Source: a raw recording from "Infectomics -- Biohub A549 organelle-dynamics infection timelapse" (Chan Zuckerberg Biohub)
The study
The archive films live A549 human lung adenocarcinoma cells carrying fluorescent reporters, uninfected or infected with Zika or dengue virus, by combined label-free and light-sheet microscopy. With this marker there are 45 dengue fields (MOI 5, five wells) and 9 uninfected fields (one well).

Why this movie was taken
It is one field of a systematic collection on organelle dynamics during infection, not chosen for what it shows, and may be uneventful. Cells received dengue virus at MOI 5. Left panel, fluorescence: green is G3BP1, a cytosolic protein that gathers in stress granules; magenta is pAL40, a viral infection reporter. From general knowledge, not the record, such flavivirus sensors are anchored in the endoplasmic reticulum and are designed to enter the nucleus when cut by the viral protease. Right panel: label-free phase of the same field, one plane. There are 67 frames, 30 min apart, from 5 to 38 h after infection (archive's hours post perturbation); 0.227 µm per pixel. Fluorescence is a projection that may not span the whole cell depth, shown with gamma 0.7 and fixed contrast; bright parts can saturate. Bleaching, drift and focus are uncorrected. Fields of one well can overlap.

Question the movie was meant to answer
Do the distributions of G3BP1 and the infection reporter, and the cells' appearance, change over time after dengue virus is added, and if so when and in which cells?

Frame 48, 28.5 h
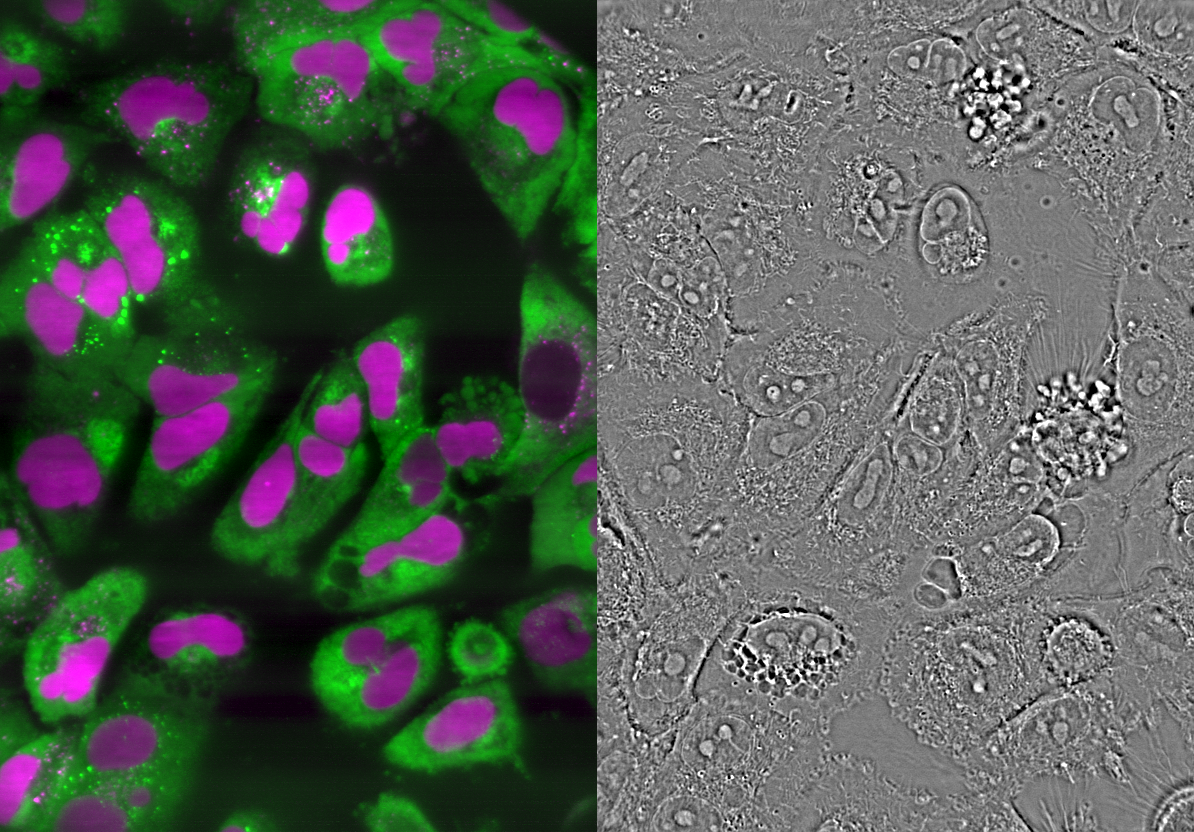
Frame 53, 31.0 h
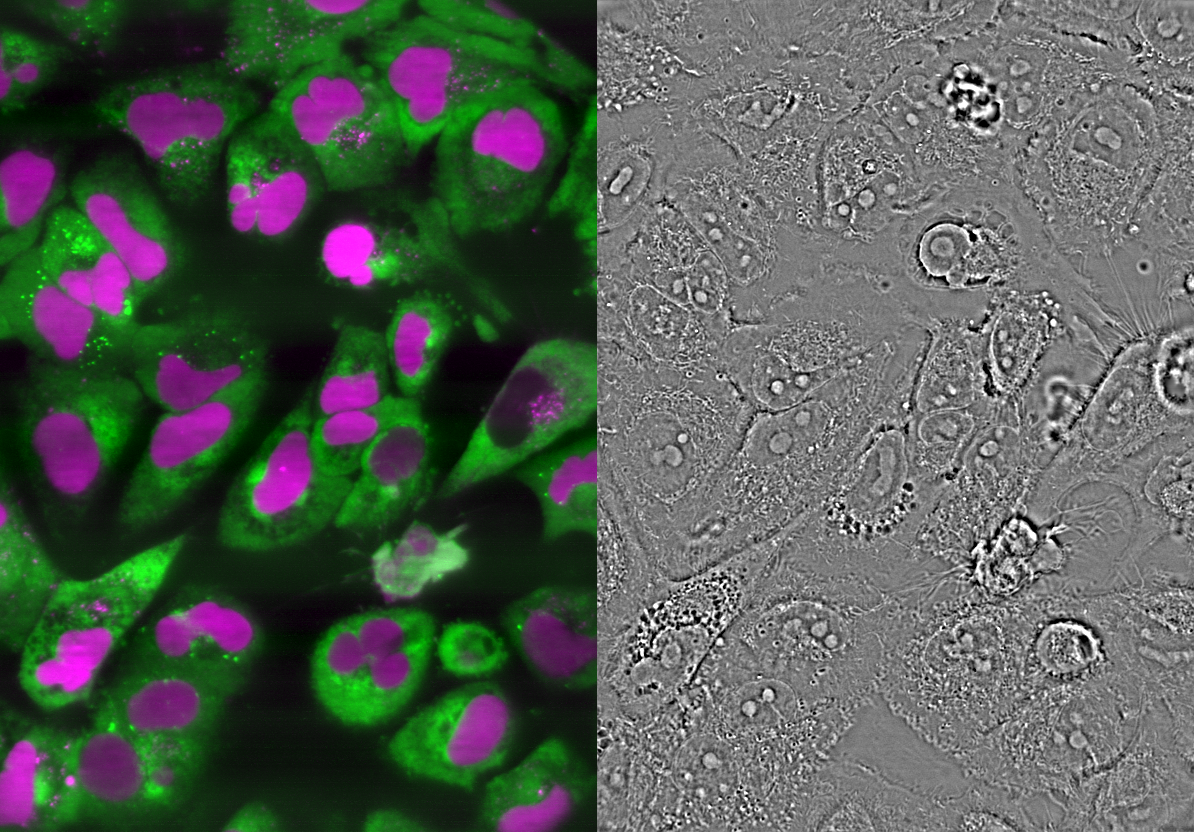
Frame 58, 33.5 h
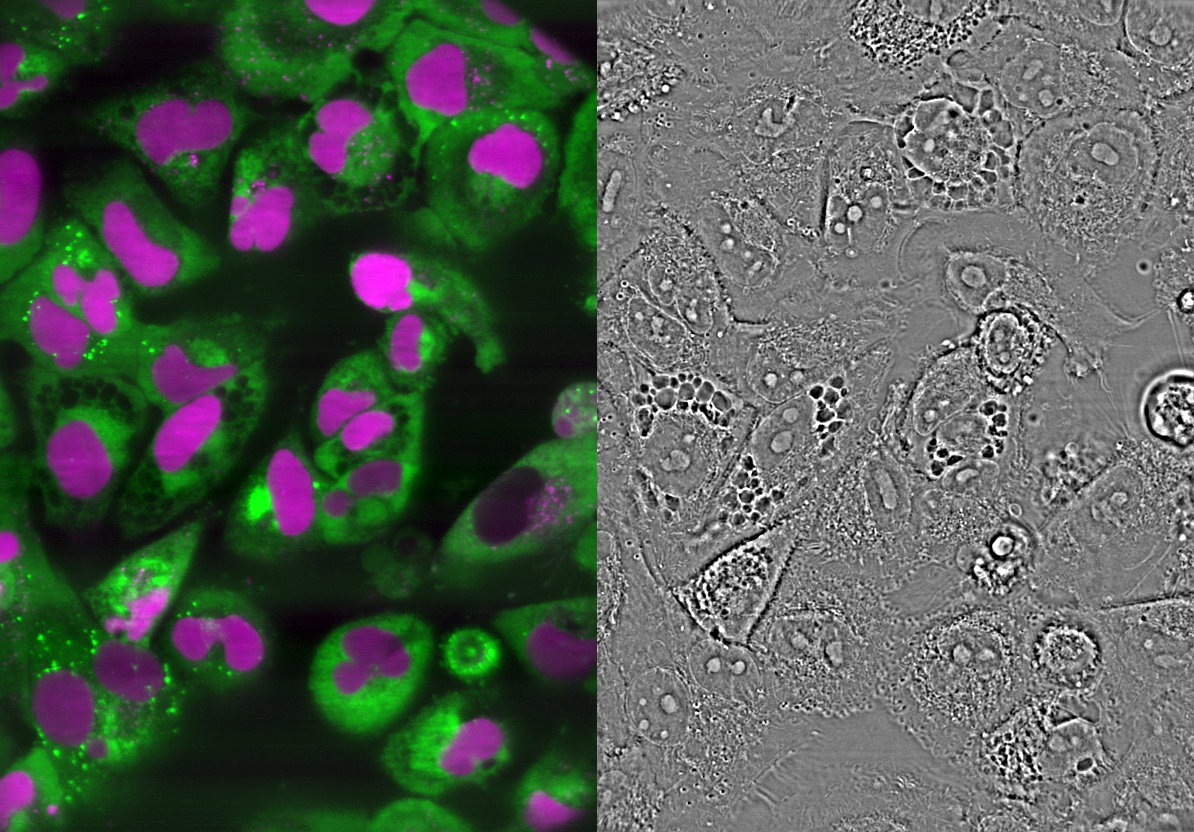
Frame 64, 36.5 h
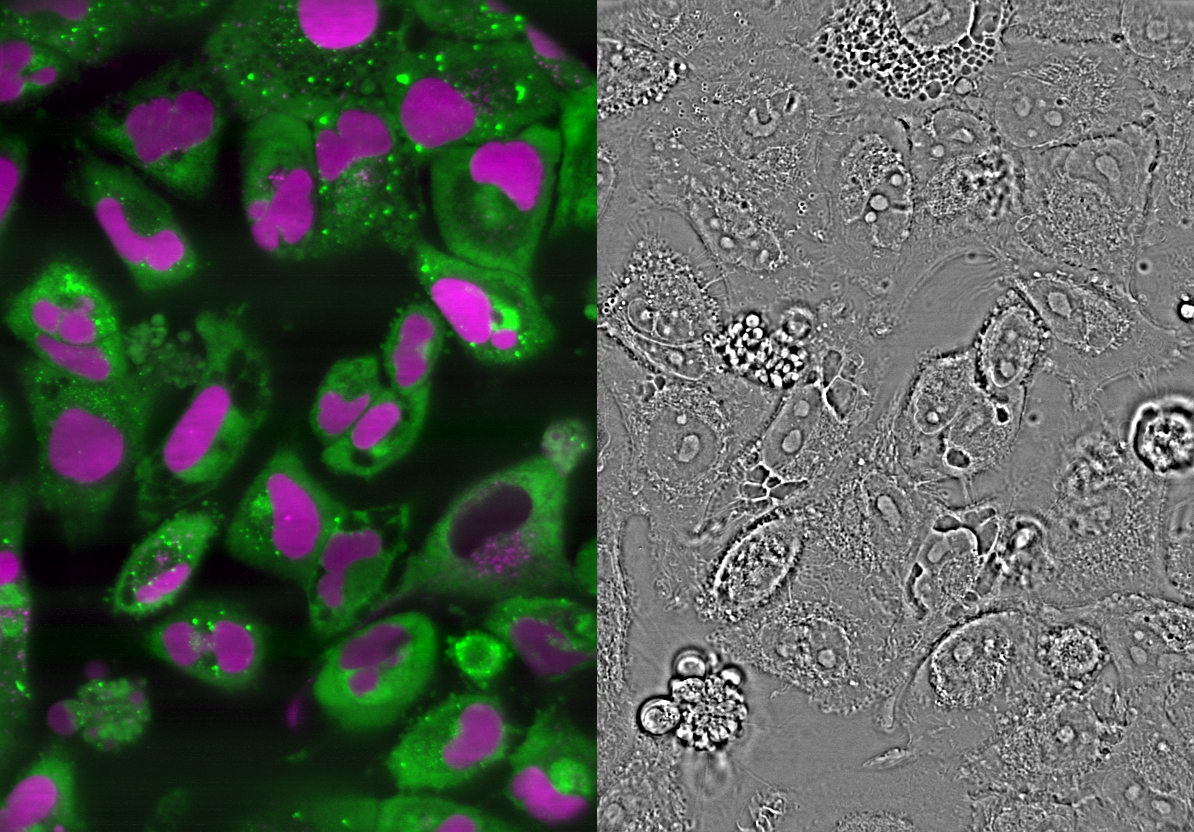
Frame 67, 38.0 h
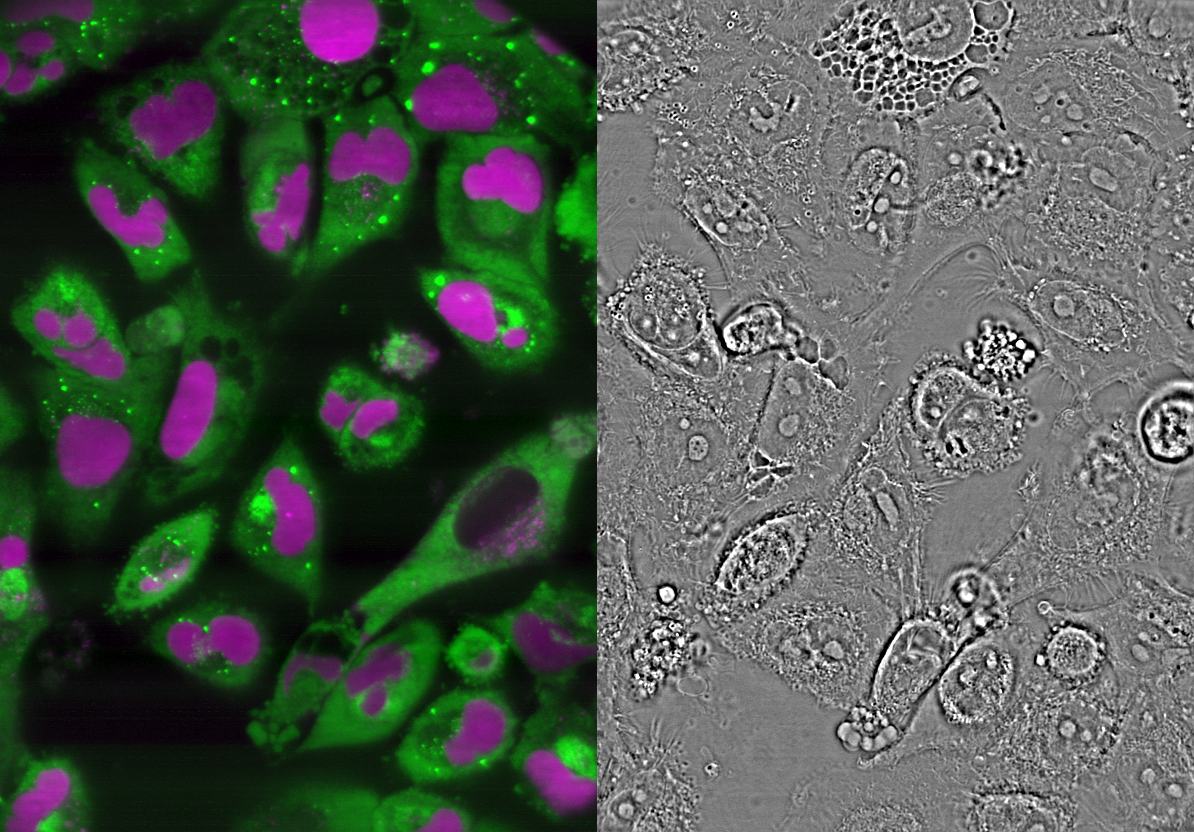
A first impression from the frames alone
G3BP1 condensation accompanies or follows loss of large vacuoles in several cells. Four cells show a similar order. The elongated-nucleus cell loses its vacuole ring by about 32 h while building a bright juxtanuclear G3BP1 body. The dumbbell-nucleus cell loses its holes by 29.5 h and rebuilds a G3BP1 patch. The upper lobed-nucleus cell has a broad ring at 35.0 h, then at 36.0 h the ring is mostly gone and bright G3BP1 bodies are present. The large round-nucleus cell clears vacuoles and then gains foci by 37-38 h. If swelling simply crowded the cytosol, condensation should peak while vacuoles are large, so the order is unexpected. A shared ER-stress or ion-flux pulse (PERK or PKR to eIF2alpha phosphorylation) could drive both events, but this is a guess. The previous notes treat the two as independent.

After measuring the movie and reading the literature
Stress-granule dots sometimes appear as vacuoles collapse
In dengue-treated lung cells that filled with clear vacuoles and then lost them, bright dots of the stress-granule protein G3BP1 increased clearly after the loss in about half of the cases followed (11 of about 22), but many cells made dots without vacuoles and a stricter test of the timing failed.

The tests that matter most are not all favourable. When only deep vacuolation is counted (n = 8) foci timing is no better than with swapped times (p 0.30-0.65). Cause could not be tested: there is no ER, lysosome, eIF2alpha or second granule marker.

Late in dengue infection some A549 cells fill with phase-lucent vacuoles that exclude G3BP1, then lose them, usually within hours. Of the reader's four cells, the round and lobed ones fit: in the round cell vacuoles clear at 36.0-36.5 h and foci go from 0 at 35.5 h to 18 at 37.5 h. The elongated cell's body begins during vacuolation and peaks after it. The dumbbell cell's patch is present before and during vacuoles; a few puncta follow.

Two G3BP1 forms need separating. A diffuse juxtanuclear patch can precede vacuoles and disperse as small foci form. Only small foci step up in pooled data; a general condensation index does not.

Across five dengue fields, 23 cleared tracks (about 22 cells, one probably counted twice) had 1.9 foci before, 2.1 during swelling and 6.0 after clearance. Twelve of 23 rose by 3 or more, against 9.4% of matched cells. Swapping clearance times reduced the step from 3.1 to 1.1, p = 0.008. Onset fell within 1.5 h of clearance in 9 of 23 tracks, came 2-7.5 h earlier in 4 and was absent in 10. Rises of 2 or more: B1 4 of 5, B2 5 of 5, A2 1 of 5, B3 0 of 1. One uninfected field showed no vacuolated cells in viewed frames and few foci.

Looking back, only 9 of 26 foci onsets had preceding vacuoles, near the 0.30 base rate; 8 of 30 uncleared episodes also gained foci, and foci form among intact vacuoles in the top-edge and a B3 cell.

Phase is one plane and fluorescence a projection of possibly partial depth, so flattening at collapse could bring foci into view. The vacuole detector needs both phase and G3BP1 holes, and cytosolic median is flat, which argues against but does not exclude this. Sampling at 30 min cannot order events within a frame; display gamma and saturation limit bright bodies. Some automatic episodes are edge or neighbour artefacts.

A shared infection clock is the main rival. Crowding is disfavoured for small foci, as they do not rise during swelling.

The record has no paper. The nearest work opened, PMC5225315, finds granules absent or suppressed in dengue-infected Huh7 cells. My searches found no report of this per-cell order.

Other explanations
1. Shared infection clock, no direct link (about 33%). For: dengue-field foci and, in most fields, vacuole area rise late; no retrospective enrichment; strict test null; swapped times alone give a step of about +1. Against: matched cells at the same frames do not step; p 0.008 at the 5% threshold.
2. Endomembrane damage recruits G3BP1 to vacuole rims (about 7%). For: collapse and foci in one 30-min frame in some cells; mechanism known (PMC10686833). Against: foci not convincingly nearer former vacuoles than distance-matched cytosol (8.6 against 9.9 px; 18 of 28 non-independent frames); 4 of 23 onsets precede clearance.
3. Measurement or projection effect (about 10%): cell flattening at collapse could bring foci into the projected depth. Against: foci are resolved among vacuoles in the top-edge cell; cytosol median is flat; nuclei look sharp. Not excluded.
4. Crowding by vacuoles: disfavoured for small foci (no rise during swelling, +0.16 against +0.58 in controls); possible for the elongated cell's patch, which begins during vacuolation.
5. Osmotic or ion-flux pulse, or ER stress through eIF2alpha: not testable here; flat cytosolic median is not a volume measurement.

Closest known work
Nearest opened: PMC5225315 (passages): dengue and Zika infection; SGs undetectable in DENV-infected Huh7 cells, arsenite SGs attenuated, an earlier finding of few sporadically oscillating SGs cited; A549 used for polysome profiling. Same virus and granule question; no vacuole hit. Left as new, if it holds: the per-cell order of vacuole loss and G3BP1 foci.
PMC10686833 (passages): stress granules form at damaged endolysosomes, with eIF2alpha phosphorylation. Same idea of membrane event then G3BP1; different trigger, no vacuole hit in the passages returned.
PMC10653888 (passages; abstract): PKR-dependent eIF2alpha phosphorylation peaking at 24 h in DENV/ZIKV infection; possible upstream pathway; text search for granules, G3BP1 and vacuoles hit only references.
PMC13497286 (passages): live G3BP1 granule kinetics in MHV and SFV; no vacuoles in the passages returned.
PMC8121593 (not opened, abstract): dengue exposure vacuolates monocytes; no G3BP1 in the abstract excerpt.
PMC11581322 (not opened, abstract): transient vacuolization with BK polyomavirus; no G3BP1 in the excerpt.
PMC7508361 (not opened): Zika in muscle cells, caspase-independent death.

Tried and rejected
First foci detector marked nuclear rims; replaced by a blob-shape and contrast filter, used at contrast 1.6. One batch returned nothing useful, rerun in a check. Unregistered tracking broke at 25.5 h; fixed in a check. Tests that did not support the claim: strict vacuole thresholds; retrospective enrichment, 9 of 26; condensation index, no step; nearness of foci to former vacuoles, weak; B3 and mostly A2. Cytosolic dilution at collapse: no change in median. Not run: hand-curated episodes scored blind, removal of the double-counted cell with recomputed p values, field-level statistics over all 45 fields (five dengue fields could be read; tool calls ended). Not possible here: ER, endolysosome, second granule marker, eIF2alpha reporter, inhibitors.

